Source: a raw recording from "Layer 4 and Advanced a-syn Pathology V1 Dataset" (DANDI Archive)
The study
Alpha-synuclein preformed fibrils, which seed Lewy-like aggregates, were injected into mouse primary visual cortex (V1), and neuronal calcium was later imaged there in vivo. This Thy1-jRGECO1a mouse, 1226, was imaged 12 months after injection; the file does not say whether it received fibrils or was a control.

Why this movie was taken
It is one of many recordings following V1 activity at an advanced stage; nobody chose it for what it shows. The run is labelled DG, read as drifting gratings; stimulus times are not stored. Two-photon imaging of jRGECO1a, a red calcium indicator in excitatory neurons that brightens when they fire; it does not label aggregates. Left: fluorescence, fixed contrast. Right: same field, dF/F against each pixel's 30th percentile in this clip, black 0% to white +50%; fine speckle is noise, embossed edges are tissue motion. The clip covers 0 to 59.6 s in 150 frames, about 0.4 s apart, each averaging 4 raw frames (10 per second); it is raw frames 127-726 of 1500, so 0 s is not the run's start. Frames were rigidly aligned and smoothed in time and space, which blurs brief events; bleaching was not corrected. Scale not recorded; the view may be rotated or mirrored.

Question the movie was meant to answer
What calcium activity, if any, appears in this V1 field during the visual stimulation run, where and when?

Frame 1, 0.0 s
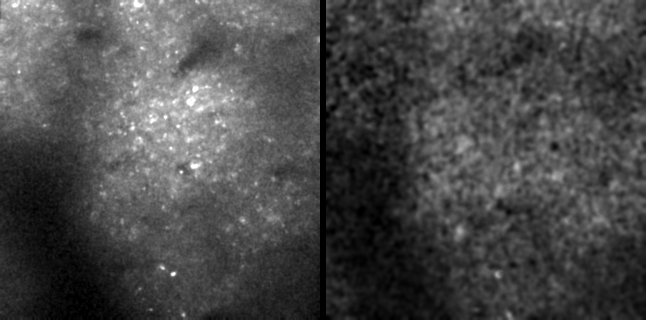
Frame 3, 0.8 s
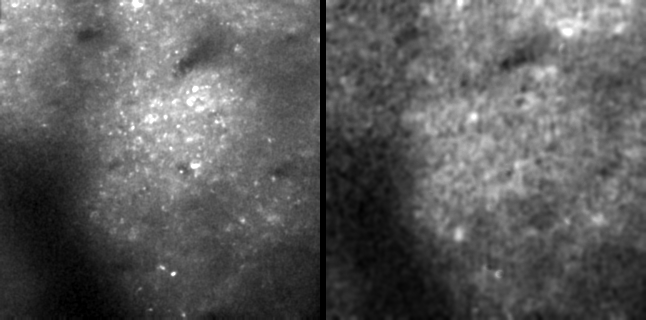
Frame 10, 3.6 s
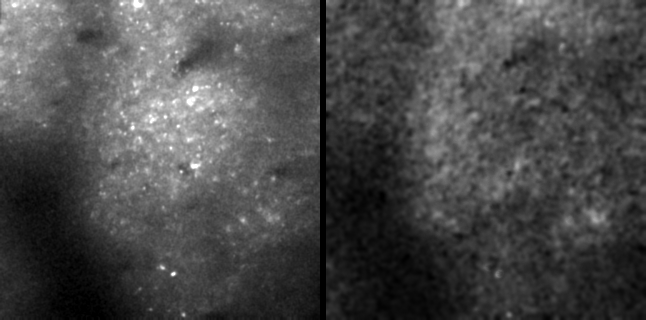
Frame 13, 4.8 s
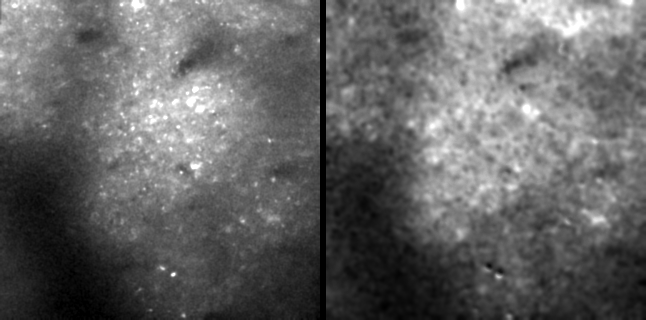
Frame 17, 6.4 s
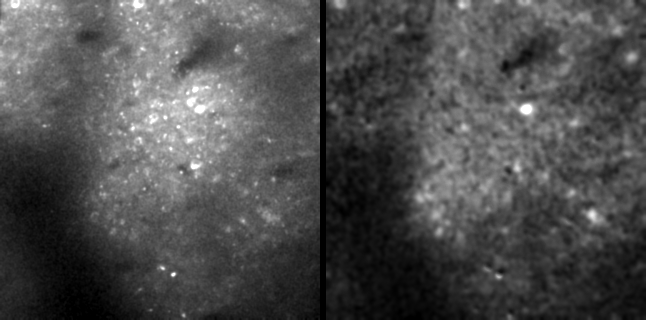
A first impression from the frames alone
Shared excitatory rises recur about every 4 s, with a regular run near 3.6 s mid-clip. Neuropil jRGECO1a rises together many times. Five successive noted peaks (18.8, 22.4, 26.0, 29.6, 32.8 s) are 3.2-3.6 s apart; earlier and later spacing is looser (about 2.4 to 7 s). The notes report a clip-wide rhythm near 4.0 s, rare in matched random traces (about 1 in 100), not convincing in other runs. A repeating grating is the simplest inference; a slow internal or arousal rhythm that sometimes holds and sometimes slips is the alternative. A fixed stimulus clock should not drift in phase, so the 3.6 s run followed by longer gaps deserves testing.

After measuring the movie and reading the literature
Visual cortex follows a 4-second clock
A patch of mouse visual cortex brightens on a steady 4-second cycle in three of four visual-stimulation runs, two mice, and in neither of two spontaneous runs, so this is most likely an ordinary response to regularly repeated gratings, although the stimulus times are not stored.

Neurons in primary visual cortex fire when a grating appears, and the mesh of axons and dendrites around them brightens too. Does the shared brightening here follow such a stimulus, or a slow internal rhythm? The deciding test, alignment to stimulus times, cannot be run because none are stored. 

The rhythm is real. Folded at 4.0 s, tissue brightness repeats so well that 15 of 15 cycles match the mean of the others, and none of 5,000 random shifts does as well. It is nearly in phase across the lit field. Motion, stray light and laser gain do not account for it. Averaging and smoothing blur single peaks, but the same processing gives no 4 s rhythm in the spontaneous movies.

It repeats in 3 of 4 stimulation runs, from two mice. The fourth fails for neuropil (9 of 15 cycles, p 0.16). Neither of two spontaneous runs shows it, including one from the same mouse (7 and 6 of 15 cycles). The first reader's note that other runs were unconvincing is therefore wrong for two of three.

Fine spatial patterns also return at multiples of 4 s out to 40 s, 9 of 9 lags, against 39% of the curve for shuffles and 85% here. A slipping oscillator would lose register. The control limits this: strong shared responses injected into spontaneous movies are recovered, but weak ones and separate tuned groups are missed. So I claim that some responsive set recurs, not that each grating has its own cells; nor can a weak spontaneous rhythm be excluded.

The 3.6 s run is not shown to be a second rhythm: five selected peaks, no spectral line. But it is not fully explained either. Only 8 of 17 peaks fall within 0.8 s of the clock, about chance, and independent jitter around 4 s yields such a run in at most 1% of simulations. The shared signal also moves 0.6-0.7 s later over the clip in both runs of mouse 1226. Gratings that differ in strength or latency, or ongoing activity, could do this; neither was tested.

I give about 90% to gratings on a fixed clock, inferred from presence under stimulation and absence without it. Reliable neuropil responses to repeated gratings are published (PMC5519560), as are tuned responses in Thy1-jRGECO1a mice (PMC6181368). The record holds no timing, and no source paper was found. Injection status is unknown, so nothing here speaks to pathology. What is left is the recovered stimulus period, not new biology.

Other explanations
(1) Internal or arousal rhythm near 4 s: ~6%. For: wandering peaks, slow phase drift, one weak stimulation run. Against: the same period in 3 runs of 2 mice, patterns in register for ten cycles, absent in 0 of 2 spontaneous runs. No pupil or running data; the spontaneous runs are from other months and one is a third mouse. (2) A separate 3.6 s rhythm: ~1%. Five selected peaks, no spectral line. (3) Gain, light leak, motion, encoding or processing: ~3%. Static specks follow with slope 0.13 where pure gain gives 1, though the all-structure contrast slope is 0.41; dF scales with F with a negative offset, unlike additive leak; motion at most 0.34 px, about 0.02 px at 4 s; no 10-frame line in frame differences. (4) Chance: rejected, 0 of 5,000 in each of three runs.

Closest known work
Nearest: PMC5519560 (passages read), two-photon of mouse V1 layer 2/3 with gratings of 0.5-0.6 s plus 1.5 s grey; neuropil is driven strongly and more reliably than cells, with spatially coherent variability. Same: shared neuropil response to repeated gratings. Differs: OGB/GCaMP6s, no fibrils, known stimulus times, about 2.1 s cycle. PMC6181368 (passages read): Thy1-jRGECO1a mice, tuned V1 responses to 8 drifting-grating directions; anaesthetised, soma focus, no fibrils. PMC8643497 (passages read): fibril-seeded mice have hyperactive and, during whisking, more synchronous somatosensory neurons; no grating rhythm. PMC11785254 (searched inside, no match). Left as new: only the recovered period of about 4 s for this dataset's unlogged stimulus, which is not biology.

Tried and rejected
Peak-time Rayleigh tests were not significant in any run. Neuropil peaks within 0.8 s of the clock: 8/17, 11/20, 11/21, 8/20 in stimulation runs, 8/11 and 5/13 in spontaneous runs, so this measure does not separate them and I do not use it as support. Cell-event period held in 635 (4.02 s, p 0.003) but the best period was 3.42 s in 636 and nothing was significant in 587 or 588. A common run clock for all four stimulation runs failed (p 0.32). First positive control (four non-overlapping groups) failed at all strengths; a second, with a shared component, worked at 2 SD or more. A combined shared-plus-tuned control at 2 SD passed R2 0.4 in 0/10 (648) and 7/10 (651), at 3 SD 10/10 in both. A first motion script failed and was rerun. Excerpting and averaging: a clip of 59.6 s is about 15 cycles of a 150 s run, so slow drift is poorly measured; 4-frame averaging and 1-2-1 smoothing blur peaks and quantise intervals to 0.4 s, which can shift peaks by a frame. The period is exactly 10 clip frames, but identical averaging, smoothing and decoding give no 4 s rhythm in the two spontaneous movies, so processing is unlikely to have made it. Two-photon single plane, no projection used. Full raw frames, pupil, running and stimulus logs unavailable.

